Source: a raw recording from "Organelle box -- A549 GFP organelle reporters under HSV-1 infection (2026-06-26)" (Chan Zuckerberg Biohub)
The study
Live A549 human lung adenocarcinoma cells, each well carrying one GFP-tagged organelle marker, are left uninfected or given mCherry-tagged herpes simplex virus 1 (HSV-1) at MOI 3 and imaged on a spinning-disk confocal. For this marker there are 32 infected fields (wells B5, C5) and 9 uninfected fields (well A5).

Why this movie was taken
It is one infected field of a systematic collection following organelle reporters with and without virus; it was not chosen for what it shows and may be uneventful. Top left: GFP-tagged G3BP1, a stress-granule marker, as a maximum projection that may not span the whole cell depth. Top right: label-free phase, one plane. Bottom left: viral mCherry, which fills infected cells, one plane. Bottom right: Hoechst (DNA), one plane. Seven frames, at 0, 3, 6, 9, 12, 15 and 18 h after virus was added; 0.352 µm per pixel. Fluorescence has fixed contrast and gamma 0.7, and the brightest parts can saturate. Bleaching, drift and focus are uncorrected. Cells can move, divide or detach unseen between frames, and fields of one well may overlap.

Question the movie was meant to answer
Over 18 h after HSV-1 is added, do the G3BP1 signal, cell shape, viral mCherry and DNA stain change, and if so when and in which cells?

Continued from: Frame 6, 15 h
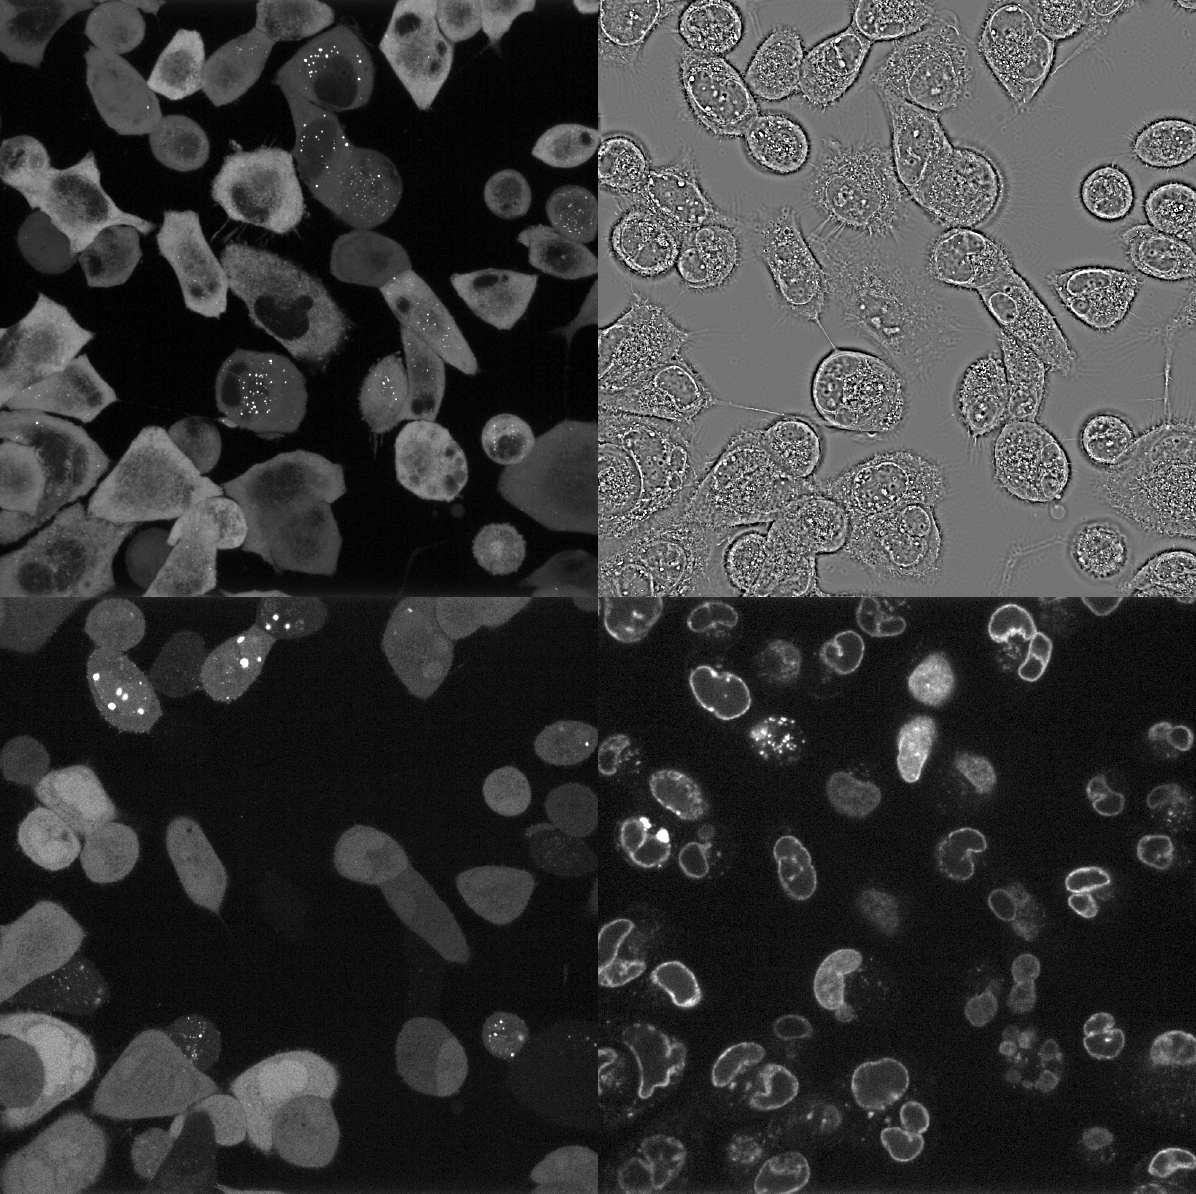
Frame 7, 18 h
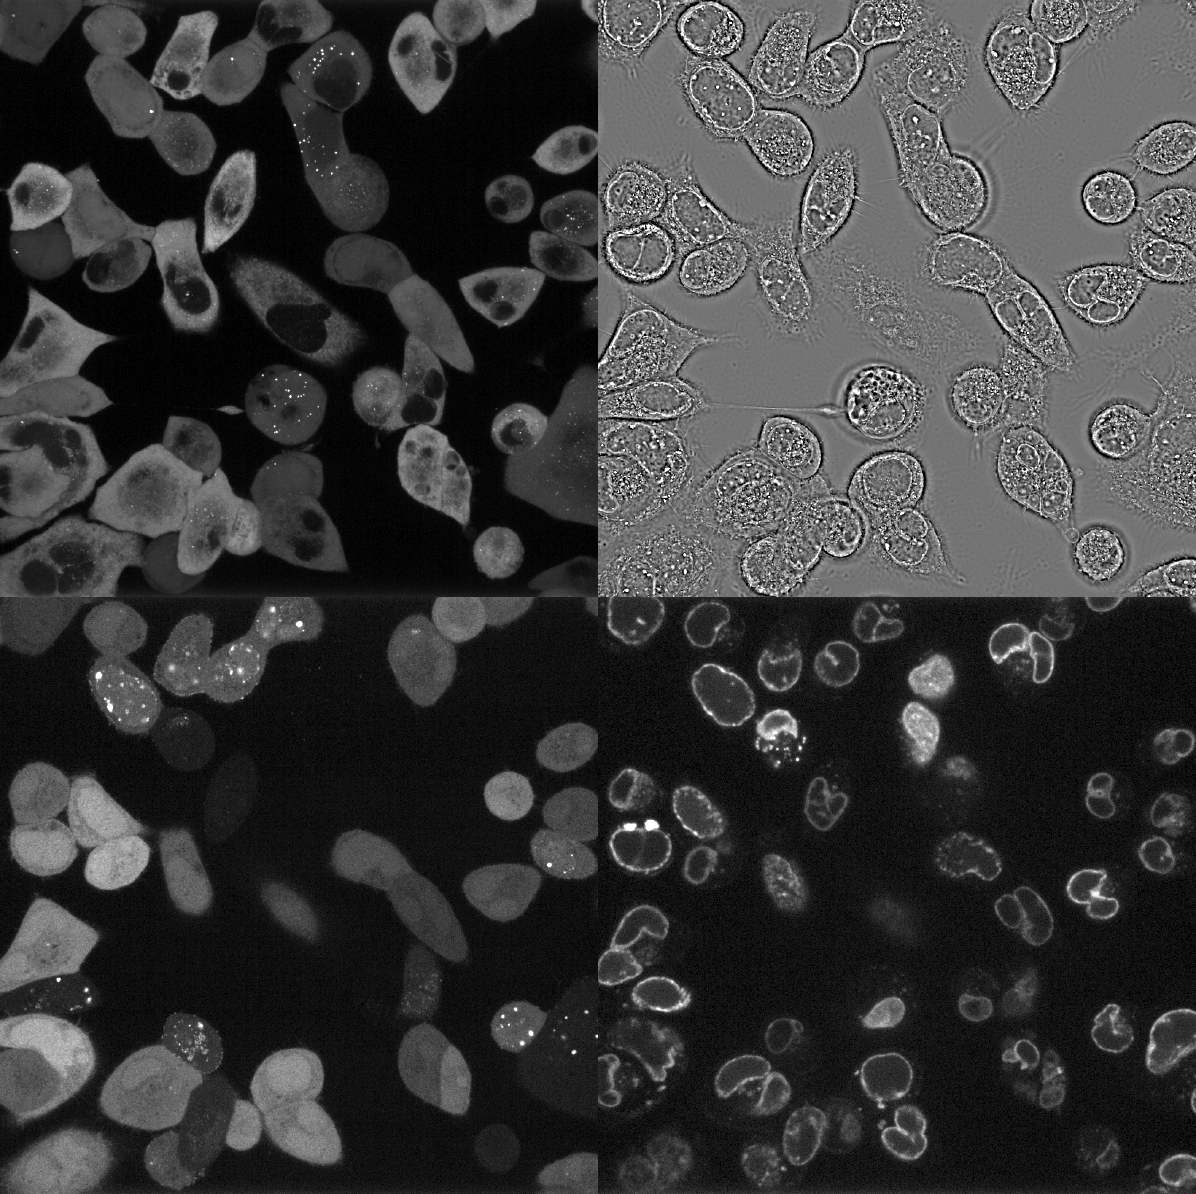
Infection is still recruiting cells without visible lysis. A formerly spread, mCherry-negative cell has pulled into a spindle, gaining faint mCherry and a chromatin rim within the same interval. Another, faintly positive at 15 h, has brightened and also acquired a rim. The two large spread cells that lost puncta earlier are brighter in mCherry, and the one at the field edge now has a sharp rim, strengthening the link between marginalisation and viral expression.

G3BP1 now fills the nuclei of several infected cells, inside a darker line that follows the chromatin rim, so nuclear entry fits better than overlying cytoplasm alone. HSV-1 is known to impair nuclear pores and the envelope late in infection (PMC6584977), but altered transport or a cleaved reporter are also possible. The elongated infected cell whose G3BP1 condensed at 15 h is smooth again and has lost nuclear exclusion too, so its puncta may have vanished with this redistribution rather than through renewed suppression of stress. Sparse G3BP1 puncta persist in other mCherry-positive cells, and in one they coincide with weak mCherry spots.

Among mCherry-negative cells, two keep prominent puncta and rimless nuclei, but puncta have faded in an attached neighbour. A large punctate cell, already round, now has vacuole-like structures, scattered puncta and a nucleus about half its 15 h area in the imaged plane; it is probably severely stressed or dying, but mCherry gives no evidence of infection. Bright mCherry puncta also appear in very dim cells, so they do not simply follow high expression.

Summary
HSV-1 replicates in the nucleus, where it can push host chromatin outward, and its proteins can counter the PKR response that would otherwise stall translation and condense G3BP1 into stress granules. At 0 h the A549 sheet was nearly confluent, with G3BP1 mostly diffuse. By 3 h many cells had contracted before any mCherry was detectable; uninfected fields instead kept spreading and dividing. Viral mCherry appeared faintly in about five cells at 6 h, brightened and spread from 9 h, and filled most cells by 18 h. Chromatin rims around pale interiors increasingly coincided with it, probably marking replication compartments. Most infected cells kept G3BP1 diffuse, whereas puncta persisted mainly in large, G3BP1-dim, mCherry-negative cells with rimless nuclei. This fits viral suppression of condensation, but a few infected cells had puncta. At 15–18 h G3BP1 dimmed and lost its nuclear exclusion in several infected cells with ringed chromatin. Some infected cells re-spread, and no lysis was visible.

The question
Partly answered. All four signals changed. Cell contraction came first (3 h), included cells that stayed mCherry-negative, and partly reversed in infected ones (12–15 h). mCherry rose from 6 to 18 h. Hoechst rims were suggestive at 3–6 h and tracked mCherry well from 9 h. G3BP1 puncta, sparse at 3 h, were clear at 6–9 h and stayed mainly in mCherry-negative cells through 18 h. Mean cellular G3BP1 fell by roughly 40%, against less than 10% in three uninfected fields, so bleaching alone does not explain it. Those fields showed no sheet-wide contraction, so early contraction probably depends on virus or inoculum, though they began sparser. Three-hour gaps, single-plane mCherry and Hoechst against projected G3BP1, and the lack of a second granule marker limit the rest.

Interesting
1. G3BP1 condenses mainly in dim, mCherry-negative cells, the opposite of what an overexpression artifact predicts. At least two spread cells lost puncta by 12 h and showed mCherry only at 15 h, so some punctate cells are probably infected but slow; others may be abortively infected or responding to neighbours. The puncta could also be RNase L-dependent bodies (PMC7008361). One cell kept puncta while its mCherry rose, so the rule is not strict. The pattern is fairly secure, the cause is not. Co-stain ICP4, phospho-eIF2α and poly(A) RNA, and test PKR and RNase L knockouts.

2. One elongated infected cell gained G3BP1 puncta at 15 h and was smooth at 18 h, when its G3BP1 had also filled the nucleus. Granule dissolution and nuclear redistribution may therefore be linked, perhaps through late nuclear-envelope impairment. Confidence is low to moderate, because the G3BP1 image is a projection. Image z-stacks every few minutes with a nuclear-barrier reporter, and immunostain endogenous G3BP1.

3. One cell carried a cluster of small DNA bodies from 6 to 18 h, yet stayed intact while its mCherry rose, so micronucleation fits better than apoptotic fragmentation. Some bodies look ringed, so micronuclei might host viral replication separately. Confidence is low to moderate. Stain ICP8, lamin and cGAS, and label new viral DNA with EdC.

